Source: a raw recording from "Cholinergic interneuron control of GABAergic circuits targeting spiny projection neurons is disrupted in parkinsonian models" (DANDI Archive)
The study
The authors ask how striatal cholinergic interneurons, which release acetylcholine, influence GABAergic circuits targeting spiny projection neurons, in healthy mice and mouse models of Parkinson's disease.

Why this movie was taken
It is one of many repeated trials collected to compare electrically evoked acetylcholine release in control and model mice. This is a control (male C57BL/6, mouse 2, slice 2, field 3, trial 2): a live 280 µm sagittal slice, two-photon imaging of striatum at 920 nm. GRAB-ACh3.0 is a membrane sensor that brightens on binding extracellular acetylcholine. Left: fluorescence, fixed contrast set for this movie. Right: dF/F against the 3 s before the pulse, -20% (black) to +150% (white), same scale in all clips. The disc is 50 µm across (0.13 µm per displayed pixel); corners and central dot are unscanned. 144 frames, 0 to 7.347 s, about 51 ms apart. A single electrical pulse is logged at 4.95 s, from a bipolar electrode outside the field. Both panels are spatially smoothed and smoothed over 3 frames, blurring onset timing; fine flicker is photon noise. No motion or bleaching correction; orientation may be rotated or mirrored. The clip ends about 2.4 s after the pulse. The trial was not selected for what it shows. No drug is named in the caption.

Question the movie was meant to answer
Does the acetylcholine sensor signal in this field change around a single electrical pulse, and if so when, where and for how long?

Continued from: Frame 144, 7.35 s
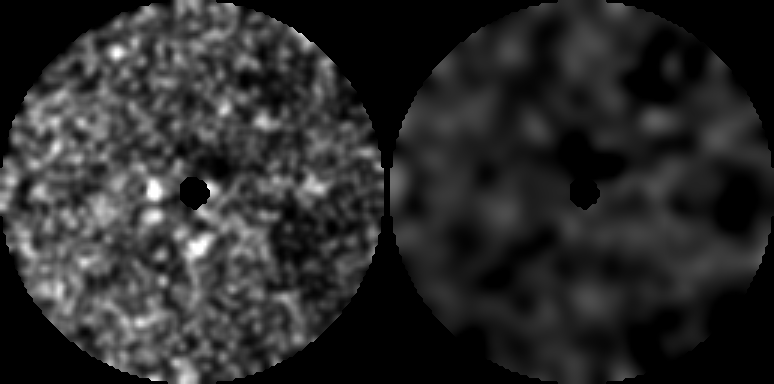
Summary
Cholinergic interneurons supply striatum with dense axons that release acetylcholine from many varicosities; acetylcholinesterase and diffusion clear it quickly. GRAB-ACh3.0 on cell membranes reports the extracellular transmitter. Before the pulse the neuropil showed no shared rise, only shifting patches that mostly resembled photon noise. Fluorescence sank by about 6% over the first 1.5 s and then levelled off; four other control fields do the same, so bleaching or fluorophore settling is likelier than falling acetylcholine. Tonic release could be hidden in the baseline.

Acetylcholine then rose across most of the field. Mean dF/F was 7% at 4.93 s, 19% at 4.98 s and 23% at its 5.04 s peak, about eighteen times the standard deviation of the pre-pulse average. It was about half that by 5.24 s, 4% at 5.39 s and near zero by 5.86 s, with a decay time constant near 0.3 s. One volley from many cholinergic axons, followed by hydrolysis, diffusion and sensor unbinding, is the likeliest explanation. In other striatal slices, esterase inhibition prolongs this sensor's single-pulse signal without significantly changing its peak [PMC13449880]. No second wave or clear undershoot followed through 7.35 s. A dim area, probably a spiny projection neuron soma, and the bright structures kept their places, so sideways drift is an unlikely cause. Postsynaptic effects and GABA release were not measured.

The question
Yes. The signal rises in the frames around the pulse, peaks about 0.1 s after it, halves in the next 0.2 s and leaves a small tail of 2 to 4% until about 5.75 s. The lift at 4.93 s is explained by three-frame smoothing and a pulse falling within that frame's scan, so it does not show release beforehand. The rise covers most of the neuropil unevenly: at the peak it averages 29% in the upper half and 17% in the lower, and one patch near the rim opposite the soma nears 90%. Broad bright and dim areas repeat between frames that share no smoothed data, so part of the unevenness is real, though varicosity density, recruitment, sensor and background fluorescence cannot be separated. The exact onset and the decay of free acetylcholine remain blurred by smoothing and sensor kinetics, and one trial says nothing about disease differences.

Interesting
1. The evoked rise was clear but small: 23% at its peak against 34 to 73% in four other control fields measured the same way, including 55% in another slice from this mouse. Few recruited axons, distance from the electrode, low release probability, muscarinic autoinhibition, unresponsive background fluorescence or high ambient acetylcholine could explain it. Confidence in the size difference: high; cause unknown. Vary pulse strength, average trials, block M2/M4 receptors, and calibrate with added acetylcholine and a muscarinic antagonist that blocks the sensor.

2. A spot about 19 µm from the centre rose to nearly 90% dF/F at 5.09 s and faded in place by about 5.34 s. A cluster of strongly recruited varicosities could do this. Confidence that it exceeds noise: fairly high; that it is a fixed release site: low. Repeat the pulse in this field, ask whether the same spot leads, and image cholinergic axons alongside the sensor.

3. No lasting undershoot followed the pulse. Cholinergic firing may not have paused, or a pause may have lowered acetylcholine too little to detect; the final level, about 2% below the reference, also occurs in other control fields and fits slow bleaching. Confidence is low because tonic acetylcholine is unknown. Record cholinergic interneurons during imaging and use tetrodotoxin to reveal tonic release.

